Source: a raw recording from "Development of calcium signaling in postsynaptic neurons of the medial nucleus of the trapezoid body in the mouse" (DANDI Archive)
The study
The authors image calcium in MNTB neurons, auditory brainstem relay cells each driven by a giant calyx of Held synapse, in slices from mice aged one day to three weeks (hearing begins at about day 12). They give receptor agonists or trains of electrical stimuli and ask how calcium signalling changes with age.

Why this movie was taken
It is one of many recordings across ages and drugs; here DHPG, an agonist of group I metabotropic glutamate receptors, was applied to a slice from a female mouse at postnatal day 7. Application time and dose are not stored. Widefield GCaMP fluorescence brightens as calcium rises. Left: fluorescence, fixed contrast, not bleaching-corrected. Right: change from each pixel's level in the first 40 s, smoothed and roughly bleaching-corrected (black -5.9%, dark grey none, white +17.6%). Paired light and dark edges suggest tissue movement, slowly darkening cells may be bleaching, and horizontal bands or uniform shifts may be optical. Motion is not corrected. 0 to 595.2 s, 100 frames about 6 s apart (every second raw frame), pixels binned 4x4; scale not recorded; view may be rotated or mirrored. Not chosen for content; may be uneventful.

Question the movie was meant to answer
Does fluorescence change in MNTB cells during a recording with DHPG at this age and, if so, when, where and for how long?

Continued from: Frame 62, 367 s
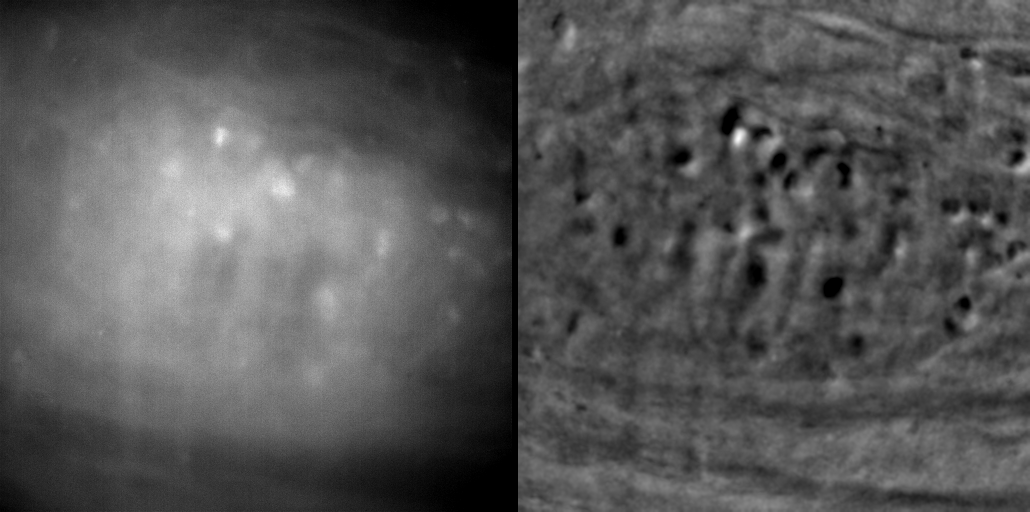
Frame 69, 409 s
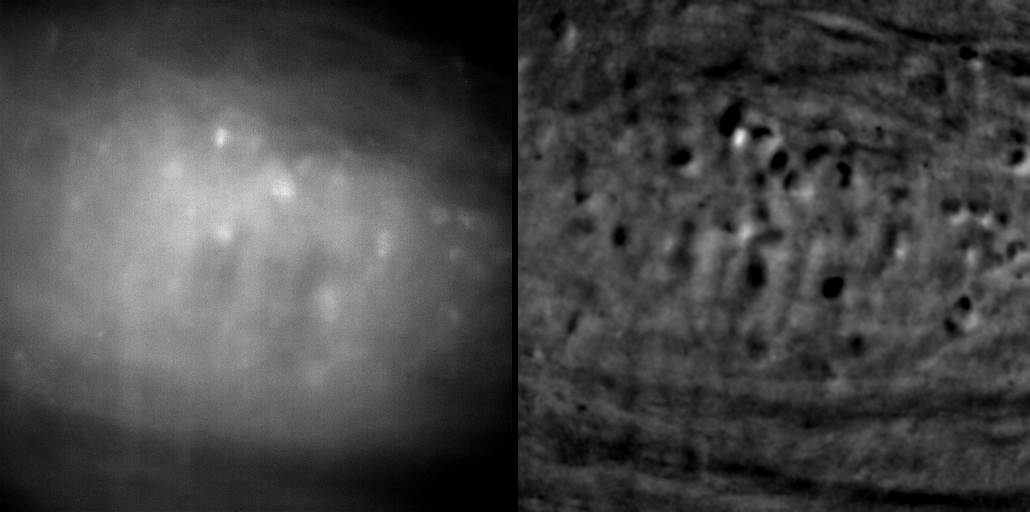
The MNTB principal neurons give no calcium response between 367 and 409 s: no soma brightens across its full area, and the border cell that rose at 337 to 355 s stays at its low level. The bands over the fibre-rich tissue dim by 385 s, stay low at 397 s, rebound at 403 s and are darkest at 409 s. The nucleus's core changes far less, so optical flicker remains likelier than axons or glia switching in step.

The dark marks stay fixed because they record where somata sat at baseline. The cells themselves still drift slowly, by about a tenth of a soma's width here, and continue to blur.

MNTB neurons carry mGluR1 and mGluR5 on their postsynaptic membrane, and at the calyx postsynaptic group I receptors, mainly mGluR1, suppress glutamate release through a retrograde signal (PMC7674593). Functional receptors at P7 are therefore plausible. Here, either the drug has not arrived or receptor signalling is not raising somatic calcium enough, in enough cells, to stand out from the widefield glow.

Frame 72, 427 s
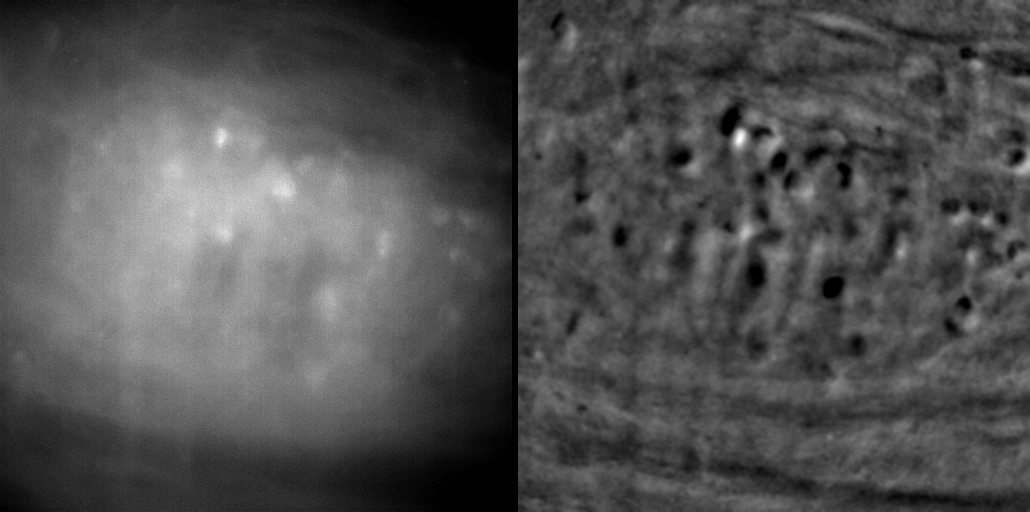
The MNTB principal neurons still give no calcium response between 409 and 427 s: no soma brightens across its full area, and none shows a transient, plateau or oscillation at this sampling. The whole slice dims slightly at 415 s and stays low at 421 s. By 427 s the bands over the fibre-rich tissue have brightened by a few percent within one sample, while somata and neuropil in the nucleus's core merely regain the small loss.

This reverses the low at 409 s and again spans both borders in step, so optical flicker remains likelier than axons or glia responding to DHPG. The small pale spots within the nucleus, which might be taken for active cells or glia, hold the same shape and contrast to their surroundings throughout. They are probably somata displaced from their baseline positions or brought nearer to focus, while the dark marks show where cells were. The border cell active earlier stays low. A group I receptor response too weak for widefield imaging cannot be excluded.

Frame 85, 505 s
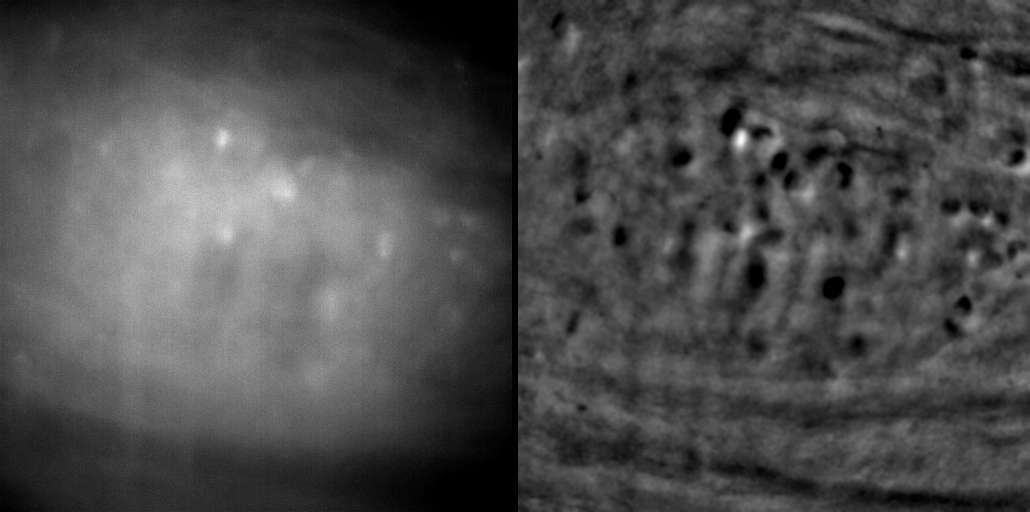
The cell at the nucleus's border becomes active again between 427 and 505 s. The soma-sized patch beside the small bright soma brightens by about 2% of local fluorescence at 457 s, stays up through 499 s and has mostly faded by 505 s. This is roughly twice as long as its first rise. It returned within one sample in the same cell, so a stray particle is now unlikely, and repeated calcium plateaus in one neuron or glial cell are more probable. Nothing links them to DHPG in particular.

No other principal neuron visibly rises. Near the lateral edge, the pale partners beside several dark marks weaken from 427 to 505 s but remain visible, probably because those somata are leaving focus and bleaching. A modest fall in resting calcium cannot be excluded.

The bands over the tracts dim at 439 s, peak at 457 s and dip again at 487 s, while the nucleus's core changes little, which adds nothing in favour of a wider cellular response.

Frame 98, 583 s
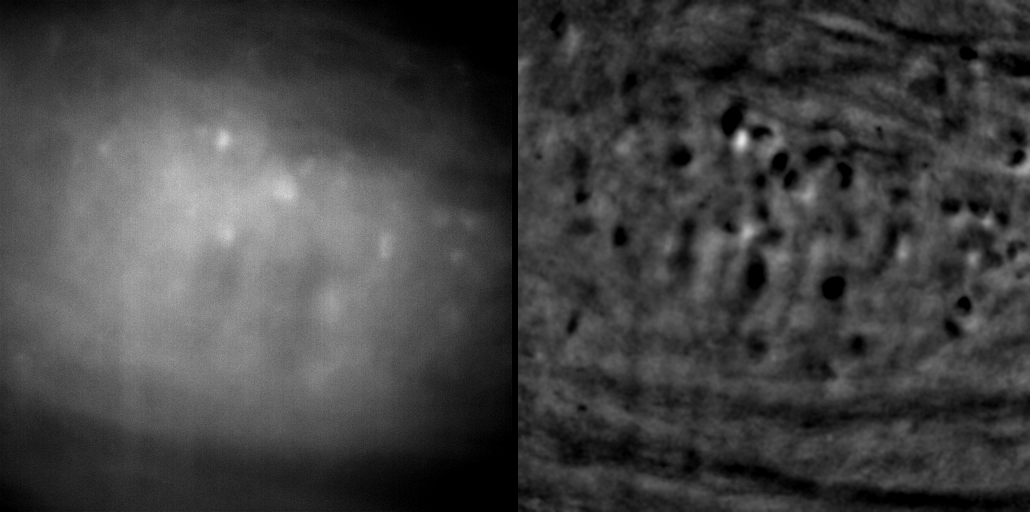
The border cell has a third and stronger episode: the patch brightens by nearly 3% of local fluorescence at 553 s and is still up at 583 s, after a small one-sample flicker at 517 s. With an earlier rise at 337 to 355 s and another at 457 to 499 s, one cell is now switching between rest and long plateaus, as an oscillating or burst-firing cell might. A growing amplitude could mean more calcium, or the cell coming nearer to focus.

The other principal neurons show no rise between 505 and 583 s. The bands over the tracts are bright from 511 to 529 s, fall by 553 s and are darkest at 583 s, while the nucleus's core fades slowly; optical flicker remains likelier than axons or glia acting in step. The lateral somata keep faint pale partners beside their dark marks.

Almost the whole recording has passed without a shared DHPG-like signal. Weak receptor coupling, poorly filled stores or small signals lost in the glow could each explain that, and without an application time the movie cannot choose.

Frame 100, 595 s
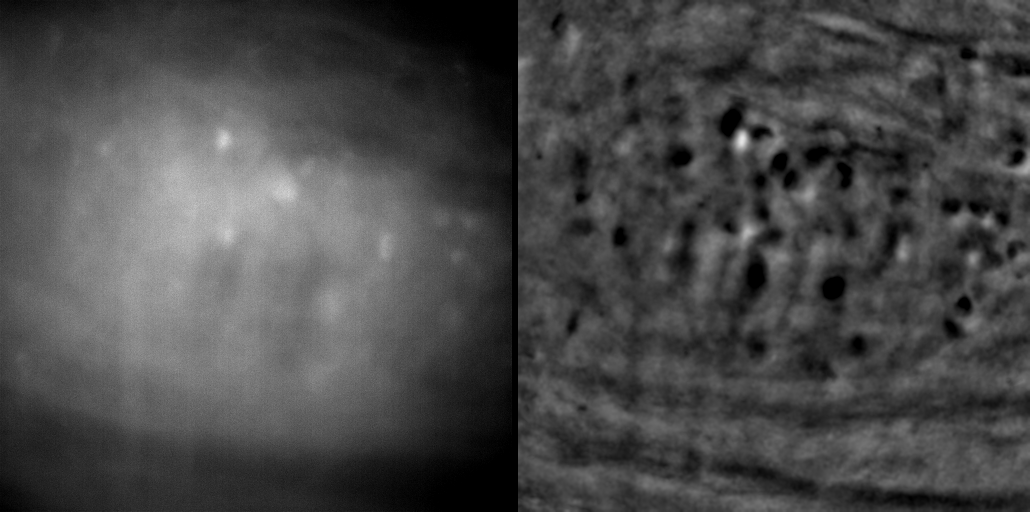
The border cell's third plateau ends: its patch is dark again at 589 s, after about 30 to 40 s, and stays down at 595 s. No other MNTB soma brightens across its area between 583 and 595 s. The bands over the tracts rebound at 589 s and keep about half of that gain at 595 s, while the nucleus's core changes little, so this is the same optical flicker and not a late response to DHPG.

Many somatic dark marks are rounded, nearly soma-sized and lack an equal light partner because the cells have both moved and blurred. The isolated bright cell ends about 1.3 of its own widths from its starting place, with its profile nearly twice as wide and half as tall, so its light has spread out of focus and need not have been lost. A lasting fall in somatic calcium cannot be excluded in such cells.

At this sampling the P7 neurons show no synchronous response like that expected from IP3-driven store release. One cell's recurrent plateaus do not establish mGluR1 or mGluR5 signalling, and their rarity does not establish its absence: drug arrival is unverified.

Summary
Each MNTB principal neuron is normally driven by one calyx of Held. Its spikes admit calcium, and it sends glycinergic inhibition to other auditory nuclei. Slicing cuts off the cochlear bursts that drive this pathway before hearing. DHPG bypasses the synapse: in other neurons, group I receptors act through Gq and IP3 to release stored calcium. MNTB neurons carry mGluR1 and mGluR5 postsynaptically (PMC7674593).

Most neurons stayed without a visible calcium rise from 0 to 595 s. One soma-sized cell at the nucleus's border was the exception: it brightened alone three times, at 337 to 355 s, 457 to 499 s and 553 to 583 s, by about 1, 2 and 3% of the local fluorescence.

The largest fluorescence change was different. The whole field brightened from 120 s, held and climbed to 253 s, and returned by about 289 s. At onset, bright nucleus and dim tracts gained the same amount of light, about 58 counts, and the return was as even. Light added over the field, perhaps with a solution change, fits better than calcium in GCaMP-rich cells. Dips over the tracts were fixed optical bands that spared the nucleus's core; recordings of other slices show the same bands.

The slice drifted throughout and left focus. The isolated bright cell moved by about 1.3 soma widths, a little over half of that by 265 s, and its profile nearly doubled in width. Its dark mark shows where it had been. A fall in resting calcium could be hidden among these changes.

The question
Fluorescence changes, but only one cell shows a change that looks like calcium. It lies beside the small bright soma at the nucleus's border, and its three plateaus last roughly 24, 48 and 36 s. They can be seen at 337, 457 and 553 s and are gone at 361, 505 and 589 s. They begin about 80 s after the field-wide brightening starts to fall, so nothing ties them to DHPG, and the cell could be a neuron or a glial cell. The 132 s frame shows the broad brightening without somata leading it.

The movie answers partly: it argues against a strong, lasting, synchronous somatic rise while cells remained traceable. It cannot exclude brief events between samples, slow or weak responses, or decreases. In another P7 slice given DHPG, several somata clearly brighten in place, so GCaMP can report somatic signals at this age. That does not show that the drug arrived here, or that these neurons lack functional group I receptors.

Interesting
1. One border cell switches on and off in long plateaus while its neighbours stay quiet. It may be firing in bursts, releasing stored calcium repeatedly, or be a glial cell. That the signal is cellular is fairly certain; its cause is not. Faster confocal imaging of that cell, with mGluR1 and mGluR5 blockers and with tetrodotoxin, would separate these.

2. Somata fade unequally: a small bright soma near one border stays distinct, an elongated one near the lateral side becomes clearer, and many others blur. Changing focal depth explains most of this, with good confidence, but cell-specific calcium or bleaching could contribute. Z-stacks with a calcium-insensitive red marker would separate these.

3. The even brightening from 120 to 253 s could be mistaken for a drug response in a whole-field average. A fluorescent solution or stray light is a guess. Applying vehicle alone, and DHPG over tissue without GCaMP, would test it.

